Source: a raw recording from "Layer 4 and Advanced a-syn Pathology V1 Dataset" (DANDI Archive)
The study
The authors injected alpha-synuclein preformed fibrils, which seed Lewy-like aggregates, into mouse primary visual cortex (V1) and imaged neuronal calcium in vivo, in layer 4 at 3-6 months and at an advanced stage at 11-13 months.

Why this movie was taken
It is one of many runs following V1 activity at the advanced stage, not chosen for its content. Live Thy1-jRGECO1a mouse 1218, 12 months after injection; whether it received fibrils or was a control is not stated. The run is labelled DG, read as drifting gratings; stimulus times are not stored. Two-photon imaging of jRGECO1a, a red calcium indicator in excitatory neurons that brightens when they fire; it does not label aggregates. Left: fluorescence, fixed contrast. Right: same field, dF/F against each pixel's 30th percentile in this clip, 0% black to +55% white; fine speckle is noise, embossed edges are tissue motion. Raw frames 16-615 of 1500 at 10 per second, 4 averaged per frame (0.4 s), 150 frames, 0 to 59.6 s. Frames were rigidly aligned (largest shift 1 px) and smoothed in time and space, so brief events are blurred; bleaching was not corrected. Scale not recorded; the picture may be rotated or mirrored.

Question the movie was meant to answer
Does fluorescence change during this visual stimulation run, and if so where, when and in what pattern?

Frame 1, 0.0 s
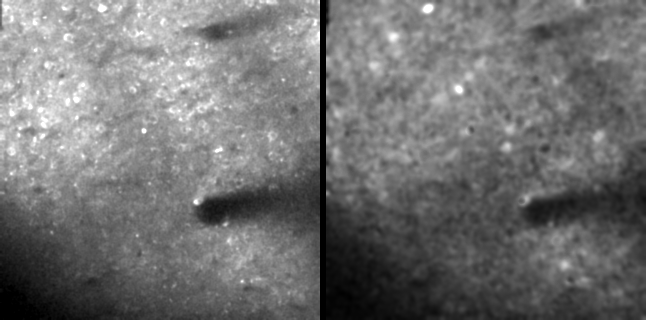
The excitatory neurons of this V1 field carry jRGECO1a, whose fluorescence rises as calcium enters during spiking. Many somata appear as rings, because the indicator is largely kept out of the nucleus, and they sit in a finely textured neuropil of dendrites and axons. Blood vessels lack the indicator and absorb light, which probably explains the two dark, elongated gaps. A few compact spots that stay solid rather than ringed could be indicator-filled cells, age-related autofluorescence, or indicator stored in lysosomes, as reported for Thy1-jRGECO1a mice (PMC6181368).

In healthy mouse V1, drifting gratings drive sparse subsets of neurons tuned to orientation and direction, on top of shared neuropil input and arousal-related activity. Synuclein pathology could disturb that balance, but aggregates are invisible here and this animal's treatment is unknown, so only the activity can be read.

At the start the network is already active. Two somata, one near the upper border and one in the upper central tissue, approach or exceed the 55% ceiling, and several others are moderately raised, while most neurons do not stand out. The surrounding neuropil also sits more than 20% above its 30th-percentile level. The vessel gaps look unraised only because dim pixels are damped; their faint glow, probably out-of-focus neuropil light, is raised too. The diffuse elevation could be shared synaptic activity, or indicator not yet bleached. The paired light-dark spot is probably tissue motion rather than firing.

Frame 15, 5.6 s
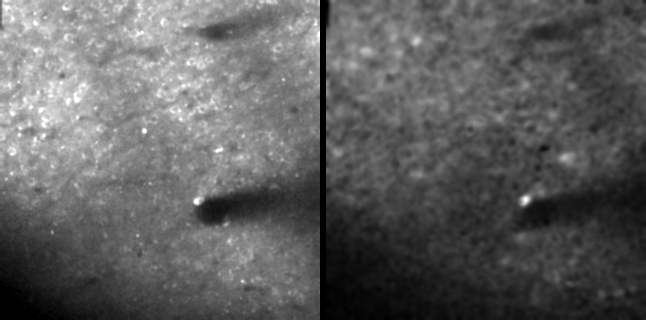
The excitatory network passes through about four seconds of vigorous, changing activity and then quietens. Different neurons dominate from moment to moment: scattered cells at 0.8 s, a group in the upper left tissue at 2.0 s, and the strongest cluster there at 3.6 s, when several neighbouring somata reach the ceiling together. Some are recruited repeatedly. The soma with faint, dendrite-like processes at 2.0 s dims by 2.8 s and brightens again at 3.6 s. The cluster has largely faded by 4.8 s, as expected when spiking slows and calcium is cleared.

Neuropil brightens by only about 4% between 0.0 and 2.0 s, then falls about 10% by 5.6 s, ending below its starting level. Shared synaptic activity explains the rise and probably much of the fall, but the high starting level is far larger than the rise, so bleaching or a slowly waning state may account for part of it. Successive gratings or a passing arousal state could each produce the bursts; without stimulus times they cannot be separated.

By 5.6 s only a few modest somatic signals remain. The bright spot at the vessel edge is now stronger, but tissue displacement there could mimic calcium entry.

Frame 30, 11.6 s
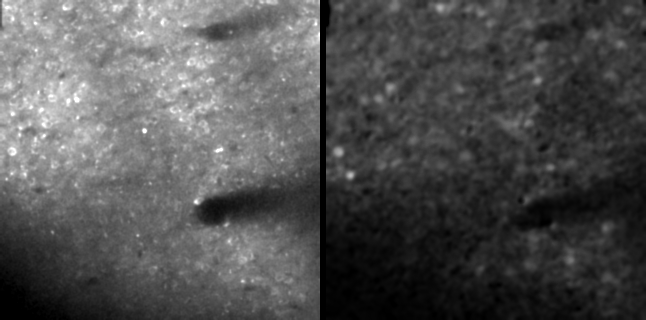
The network enters a second bout of activity, sparser than the first and carried by scattered neurons on separate schedules. After a quiet 6.4 s, when embossed texture indicates tissue motion, two somata toward the left border brighten by 7.6 s. Both stay raised for about three seconds, the one nearer the border strongest at 9.2–10.0 s, which probably requires sustained or repeated spiking. A soma to their right flashes to a peak at 8.4 s and has largely faded by 9.6 s. A very bright cell at the upper border lights at 8.0 s and weakens from 9.6 s. Another soma climbs gradually from 7.6 s to a peak at 10.0–10.4 s and is gone by 11.6 s, when a different neighbour is lit.

Such staggered recruitment would fit differently tuned cells responding to changing gratings, but spontaneous activity could also produce it. Neuropil brightens to 8.4 s, rises again slightly at 10.8 s and begins to fall by 11.6 s, so shared input probably waxes and wanes alongside this selective firing.

The vessel-edge spot dims after 5.6 s, is strong again at 9.2–10.4 s and fades by 11.2 s; motion or real calcium entry remains possible.

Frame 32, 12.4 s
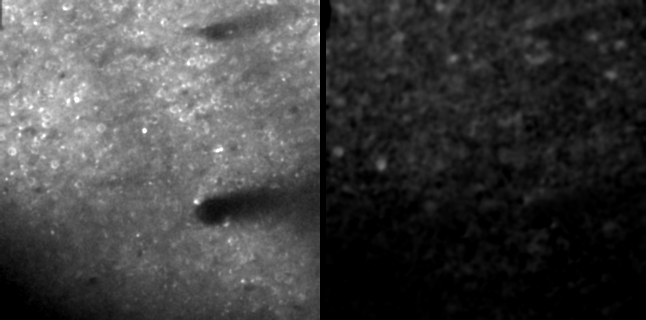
The network settles into a trough. Neuropil signal, still moderately raised at 11.6 s, falls across nearly the whole field within 0.8 s. The drop is broad and fast, fitting a shared loss of synaptic drive followed by calcium clearance. Ring-shaped somata stay as sharp as before and compact inert spots do not dim with the tissue, so a shift in focal depth or illumination is an unlikely cause.

A few neurons keep their own schedules against this decline. Near the left border, the lower of the two lit somata fades at 12.0 s and is gone by 12.4 s, while its upper neighbour stays lit to 12.0 s and then dims. A third soma to their right switches on at 12.0 s and has begun to weaken by 12.4 s. Toward the upper tissue, a few modest signals appear, one forming a ring, as expected when calcium rises in cytoplasm around an indicator-poor nucleus. Somatic firing is therefore partly decoupled from the neuropil, though whether gratings drive these cells remains unknown.

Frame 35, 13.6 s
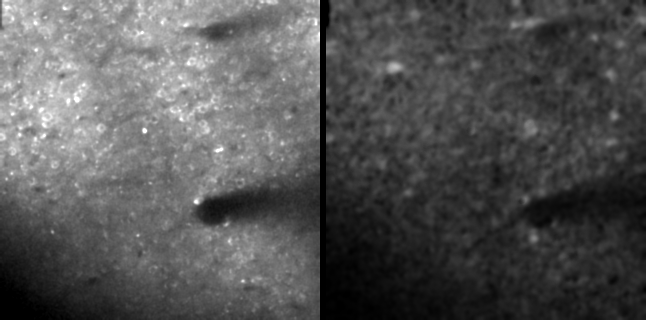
The network climbs out of its trough as shared activity returns. Neuropil stays low through 12.8 s, then brightens across most of the tissue at 13.2 s and further at 13.6 s, about 9% in all, as expected if many dendrites and axons take up calcium together. The faint glow within the lower vessel rises by a similar fraction, as expected if it is out-of-focus neuropil light, so the vessels do not help to identify the cause. Ring-shaped somata stay sharp, which makes a focal shift less likely.

Individual neurons hand over during this recovery. The soma toward the left border is nearly gone by 12.8 s, while a small upper cell is brightest then and weakens afterward. An upper-left soma, barely raised at 12.8 s, is clearly lit at 13.2 s and brighter at 13.6 s, so it probably keeps firing. A ring-shaped cell right of centre joins only at 13.6 s. The elongated streak beside the upper vessel could be tissue displacement.

A new grating or renewed arousal could drive this.

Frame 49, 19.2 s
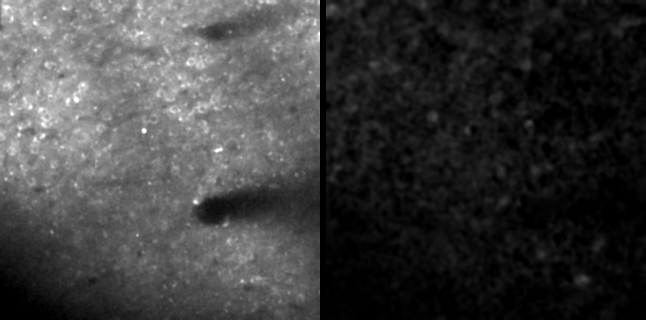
The network builds a third bout of activity whose somatic firing peaks at 16.8–17.2 s, then drops into a deep trough. The recovery seen at 13.6 s stalls first: neuropil dims by 14.4–14.8 s, although a cell right of centre strengthens. Neuropil then rises about 10% across most of the tissue to a peak at 16.0 s, before the strongest somatic firing, and is already ebbing at 17.2 s. This order suggests that shared input builds before many neurons fire vigorously. A smaller shared rebound follows at 18.4 s.

Recruitment shifts between cells. At 16.4 s a soma left of centre and another below the vessel lead. By 17.2 s several cells near the left border, one in the upper left and one right of centre reach or approach the ceiling. That last site is active from 13.6 s, by one cell or close neighbours. An upper-tissue group is lit with the rebound at 18.4 s.

By 19.2 s both somatic and neuropil signals have collapsed toward baseline, probably through lost drive and calcium clearance. The absolute level is the lowest so far, but a slow decline adds to it, and the trough at 12.8 s was deeper relative to that decline. Ring-shaped somata stay sharp, making a large focal shift less likely. A grating ending or waning arousal would both fit.

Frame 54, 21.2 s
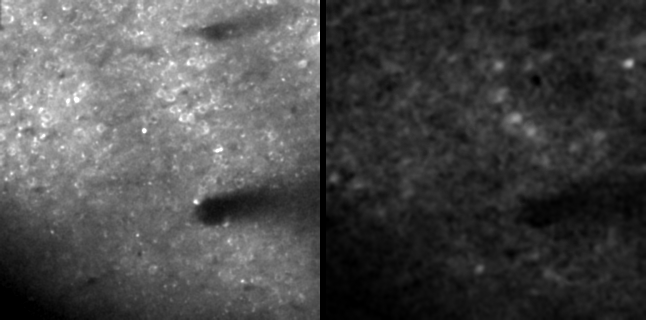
The network stays in its trough until 20.8 s, then re-engages abruptly. Neuropil sinks slightly below its 19.2 s level, yet a few neurons fire on their own. One soma right of centre peaks at 19.6 s, holds to 20.0 s and is almost gone by 20.4 s, while two compact signals beside the upper vessel outlast it and fade by 20.8 s. Such isolated events show that excitatory cells can be active without a strong shared signal.

Between 20.8 and 21.2 s, neuropil brightens about 8% across most of the tissue. The lower vessel's faint glow rises by the same fraction, as out-of-focus neuropil light would, but compact inert spots barely change, which fits renewed synaptic drive better than a change in illumination. A diagonal group of somata between the vessels and a cell near the right border light up strongly. Several were already faintly raised at 20.8 s, so here some somata appear to lead rather than follow the neuropil, although temporal smoothing limits that ordering. A new grating or an arousal shift could trigger this onset.

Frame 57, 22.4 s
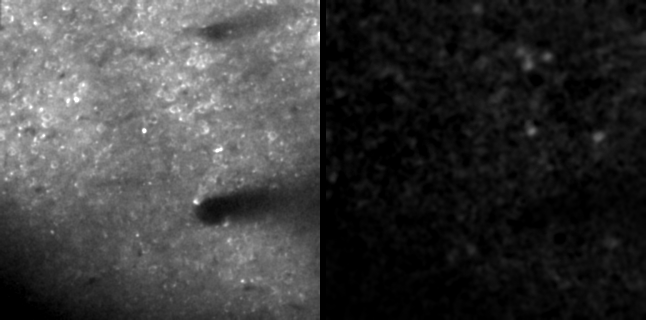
The renewed network drive proves to be a short pulse. Neuropil rises further to a peak at 21.6 s, about 14% above its 20.8 s level, falls by 22.0 s and is near baseline by 22.4 s. Compact inert spots again fail to rise with it, so a calcium signal remains the best reading. So fast a decline suggests that shared input stopped soon after the peak and that indicator signal then decayed as calcium was cleared.

Neurons that were active together drop out at different times. The cell near the right border weakens at 21.6 s and is gone by 22.0 s. In the diagonal group, the upper somata fade by 22.0 s, but the lowest stays lit to 22.4 s. A soma toward the right border, faint at 21.2 s, brightens strongly at 21.6 s and also outlasts the neuropil, as does a small group below the upper vessel. Those survivors probably kept firing, since jRGECO1a signal in Thy1 mice halves in under 0.2 s once firing stops (PMC6181368), although larger calcium loads could prolong it. The diagonal group therefore does not behave as one locked ensemble. A brief grating response or a spontaneous burst would both fit.

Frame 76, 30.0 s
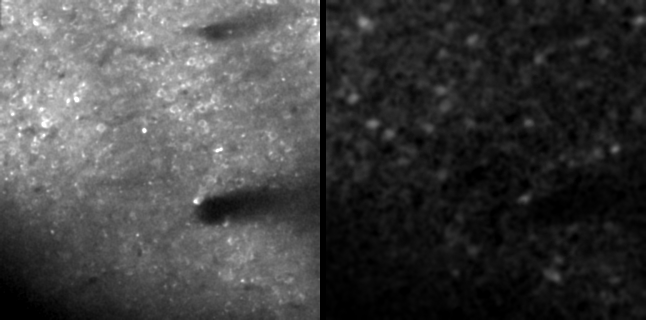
The network alternates between shared activation and quiet rather than building another long bout. Neuropil peaks at about 24.0 s, falls to a trough at 25.6 s, rebounds about 12% to 26.8 s, falls to near silence at 28.4 s and rises about 11% again by 30.0 s, on both sides of the lower vessel. Repeated rebounds argue against bleaching as the main cause and fit pulses of shared input with calcium clearance between them.

Each pulse engages a different mix of neurons. An upper-left soma is active at 23.6 s, absent at 24.8 s, and lit again at 26.4 and 27.6 s. A cell below the lower vessel fires most strongly at 24.0–24.4 s, with the neuropil peak, is dark at 26.4 s while neuropil is climbing, and fires again at 27.2–27.6 s as neuropil falls, so its link to the shared signal is loose. By 30.0 s many modestly bright somata, several toward the left border, share the load.

The vessel-edge spot returns at 26.4 and 30.0 s with raised neuropil. Real calcium entry or arousal-linked movement could explain that pairing; gratings or spontaneous fluctuations could pace the pulses.

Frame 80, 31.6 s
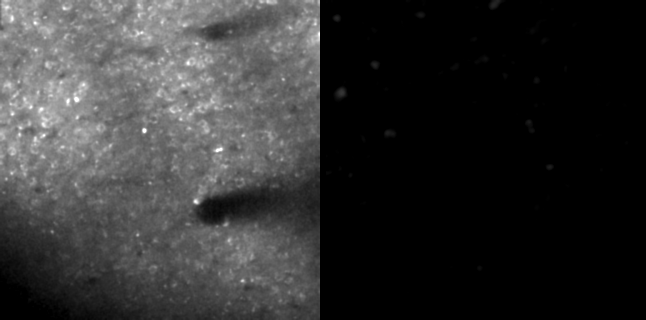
The network's latest shared pulse ends, and the field falls into a trough. Neuropil holds through 30.4 s, weakens by 30.8 s and is at or below its reference level nearly everywhere by 31.6 s, with the upper tissue fading last. This probably reflects lost synaptic drive followed by calcium clearance. The absolute level is below that at 19.2 s, but much of that difference is slow decline; the fall itself is of similar size. Ringed somata stay distinct, so a focal shift is not needed to explain the drop.

Individual neurons hand over during the decline. An upper-left soma and one left of centre peak at 30.4 s and are gone by 31.2 s. Of two neighbours toward the left border, one fades rapidly while the other stays active and is still faintly lit at 31.6 s. A separate cell nearer the border brightens only as neuropil falls, again suggesting firing partly independent of shared input.

The vessel-edge spot fades with the neuropil, which does not separate calcium entry from movement.

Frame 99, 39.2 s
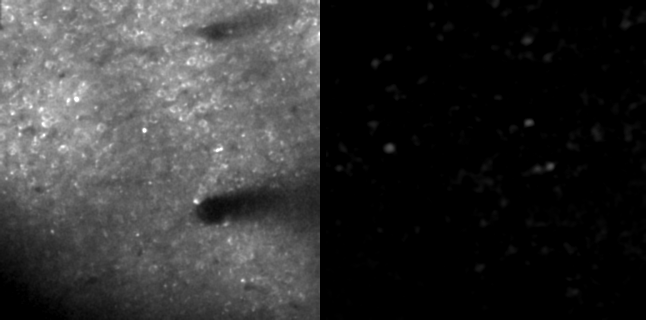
The network leaves its trough for one shared pulse, then stays quiet. Neuropil is still low at 32.8 s, rises across most of the tissue by 34.0 s, and has largely fallen by 35.2 s, with a local remnant toward the upper left at 36.8 s. The rise is about 9–10% above the preceding trough, similar to the pulses at 13.6 and 30.0 s; it looks modest mainly because the underlying level has slipped below reference, so weaker synaptic drive need not be assumed.

A soma below the upper vessel is faint before the neuropil rises, peaks with it at 34.0 s and then weakens. Several somata right of centre are brighter at 35.2 s, so firing appears to pass between cells as shared input fades. Two of these are gone at 36.8 s, when a different neighbour is lit, and both return by 39.2 s despite low neuropil. Their repeated pairing could reflect similar tuning or common input, but two episodes could be coincidence.

The vessel-edge spot returns at 34.0 s and again, faintly, at 36.8 s with little nearby neuropil activity, weakening its link to shared drive.

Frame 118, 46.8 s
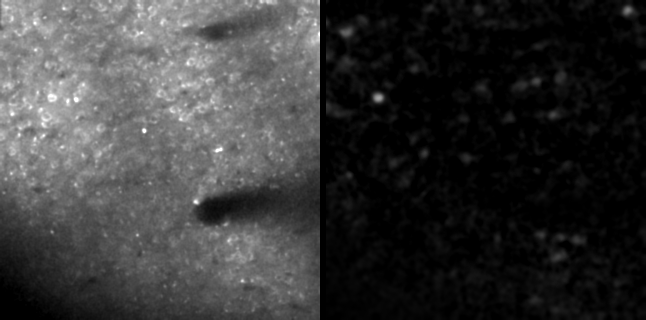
The network fires a shared pulse, falls nearly silent, and then recovers in a second, stronger pulse. At 40.4 s neuropil is modestly raised, about 6% above its earlier low, while somata respond strongly. The right-of-centre soma already faint at 39.2 s reaches the ceiling, joined by an upper-left soma and several neighbours toward the right border. By 41.6 s most of these have dimmed and a different, scattered set is lit, including a neighbour of the brightest cell, so recruitment turns over within about a second, although slight tissue motion then may exaggerate the number.

Activity wanes by 43.2 s, and at 44.4 s essentially the whole field is at or below reference. Ringed somata remain distinct, so lost drive and calcium clearance probably dominate. From 45.2 s neuropil climbs across the whole tissue to 46.4 s, about 14% above the trough and larger than the pulse at 40.4 s, although the lowered baseline makes it look faint. It is already falling at 46.8 s, when cells below the lower vessel are lit.

The upper-left soma is dark at 41.6 s, lit at 43.2 s, silent at 44.4 s, and active again from 45.6 s, strongest at 46.0–46.4 s with the neuropil. Its repeated episodes could reflect tuning to recurring gratings or intrinsic excitability.

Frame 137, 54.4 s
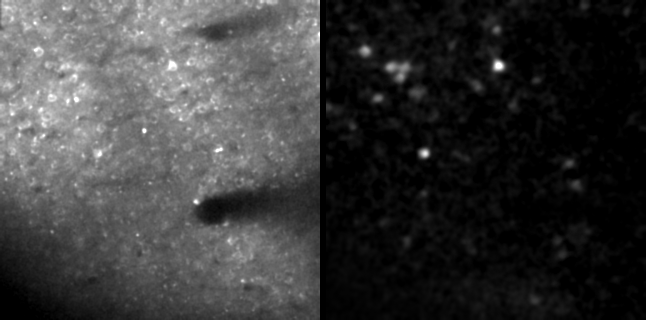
The network drops from its shared pulse into near silence, produces two more pulses, and then fires a strong burst in a few excitatory neurons. The upper-left soma lit at 46.8 s is dark by 48.0 s, and almost the whole field is below reference at 48.4–48.8 s. Ringed somata stay distinct, so lost drive followed by calcium clearance probably explains most of this.

Neuropil then climbs about 16% across the whole tissue to 50.0 s, as large a shared rise as any in the clip so far, although the lowered baseline makes it look faint. Few somata stand out with it. A second rise of about 8%, stronger toward the left, peaks at 52.4 s. Shared activity has therefore not been lost to bleaching. A central soma just detectable at 49.2 s peaks at 50.0 s and is gone by 51.2 s.

By 53.2 s neuropil has ebbed, yet a tight upper-left group is faintly raised. It is brightest at 54.0 s; an upper-central soma then reaches the ceiling at 54.4 s and another left of centre nears it. The earlier upper-left soma returns weakly too. Neuropil rises only about 4%, so this is selective firing rather than a large field-wide pulse. Shared tuning to a new grating or local recurrent excitation could recruit these neighbours.

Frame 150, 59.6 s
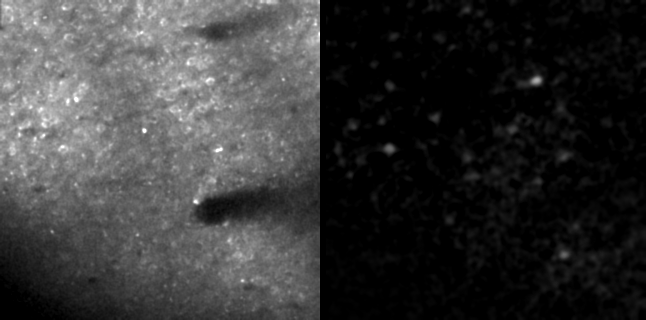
The network loses its selective burst within a second, passes through one of its quietest moments, fires one more shared pulse, and ends the clip in sparse, weak activity. By 55.2 s the upper-left group and the two brightest somata have largely faded, while a different soma right of centre lights up and neuropil rises locally below the lower vessel. At 56.0 s almost nothing exceeds reference, although ringed somata remain distinct, so lost drive and calcium clearance probably dominate.

Neuropil then rises about 10% across the tissue to a peak at 57.2 s, although the lowered baseline makes it look faint. One neuron below the lower vessel is prominent at 56.8 s, before that peak, and gone by 58.0 s. The upper-left group returns with the pulse, strongest at 57.2 s but weaker than at 54.0 s, supporting shared input or tuning. By 59.6 s the right-of-centre soma from 55.2 s fires again, a left-sided cell strengthens, and neuropil rises slightly toward the right.

Overall, V1 activity comes in irregular shared pulses with changing, sometimes recurring neurons; grating-driven and spontaneous activity remain inseparable, and nothing here identifies synuclein effects.

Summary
In this V1 field, excitatory neurons report spiking as jRGECO1a brightening in ring-shaped somata, while the neuropil sums calcium in many dendrites and axons. The network alternates between shared pulses and troughs. It is active from the start, with vigorous firing until about 4 s, and further bouts follow near 7–11 s and 13–18 s, with somatic firing peaking at 16.8–17.2 s. Shorter pulses peak near 21.6, 24, 26.8, 30, 34, 40.4, 46.4, 50, 52.4 and 57.2 s. Troughs fall around 12.8, 20.4, 25.6, 28.4, 32, 44.4, 48.4–48.8 and 56 s. At 54.4 s a few somata fire strongly while neuropil rises only about 4%.

Different neurons carry successive pulses, and some return. Falling signals probably reflect lost synaptic drive followed by calcium clearance. Later pulses are not weaker: neuropil rises 14–16% from trough to peak at 46.4 and 50.0 s, like the 15% at 21.6 s. They look faint because the level between pulses falls about 18% between 6.4 and 25.6 s and a little more afterward. Bleaching, falling tonic activity or changing arousal could cause that slide. Compact inert spots keep their brightness over the pulses and over most of the slide, so a general loss of light or focus is unlikely.

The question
The movie answers this partly. Fluorescence clearly changes during the run. Neuropil rises and falls across nearly the whole tissue in pulses of mostly 6–16%. The lower vessel's faint glow follows in proportion, probably as out-of-focus neuropil light, but five compact spots showed no average rise over six pulses while tissue around them rose about 13%, which supports calcium rather than illumination. Scattered somata brighten in irregular, changing combinations, most clearly at 3.6, 17.2, 21.2–21.6, 40.4 and 54.4 s. Single cells remain active in quiet neuropil at 22.4 and 39.2 s.

Whether gratings cause these changes is unanswered: no stimulus times are available, and pulses often come 2.4–3.6 s apart but without a regular rhythm. A spontaneous-activity run from another mouse in this dataset, treatment also unknown, shows neuropil pulses of about 4–15%, so pulses alone do not show a visual response. The slow decline cannot be separated from bleaching, and nothing here shows an effect of synuclein.

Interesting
1. Somatic firing is partly decoupled from neuropil. At 54.4 s a few cells fire strongly with little shared rise, while at 50.0 s the largest shared rise engages few bright somata. Local or tuned input could recruit cells without widespread drive, and long-range or out-of-plane axons could fill neuropil without local spiking. I am fairly sure of the pattern, not the cause. Neuropil-corrected traces aligned to stimulus, running and pupil size would test it.

2. Some somata appear to recur: an upper-left soma at 40.4, 43.2 and 46.0–46.4 s, one below the lower vessel at 24.0, 27.2 and 56.8 s, and one left-sided soma at 39.2 and 59.6 s. This could reflect stable tuning or intrinsic excitability. Confidence is moderate for the recurrence, because close neighbours could be confused, and low for its meaning. Repeated randomized gratings and blank-screen runs would separate these.

3. A few compact spots persist without following the pulses. The brightest, in the central tissue left of the midline, sits at the display ceiling, so only its persistence can be judged. They could be lipofuscin, indicator stored in lysosomes (reported in Thy1-jRGECO1a mice, PMC6181368), or unhealthy filled cells. Confidence in their persistence is high, in their identity low. Spectral imaging, then matched histology for lysosomes and phosphorylated synuclein, would help identify them.

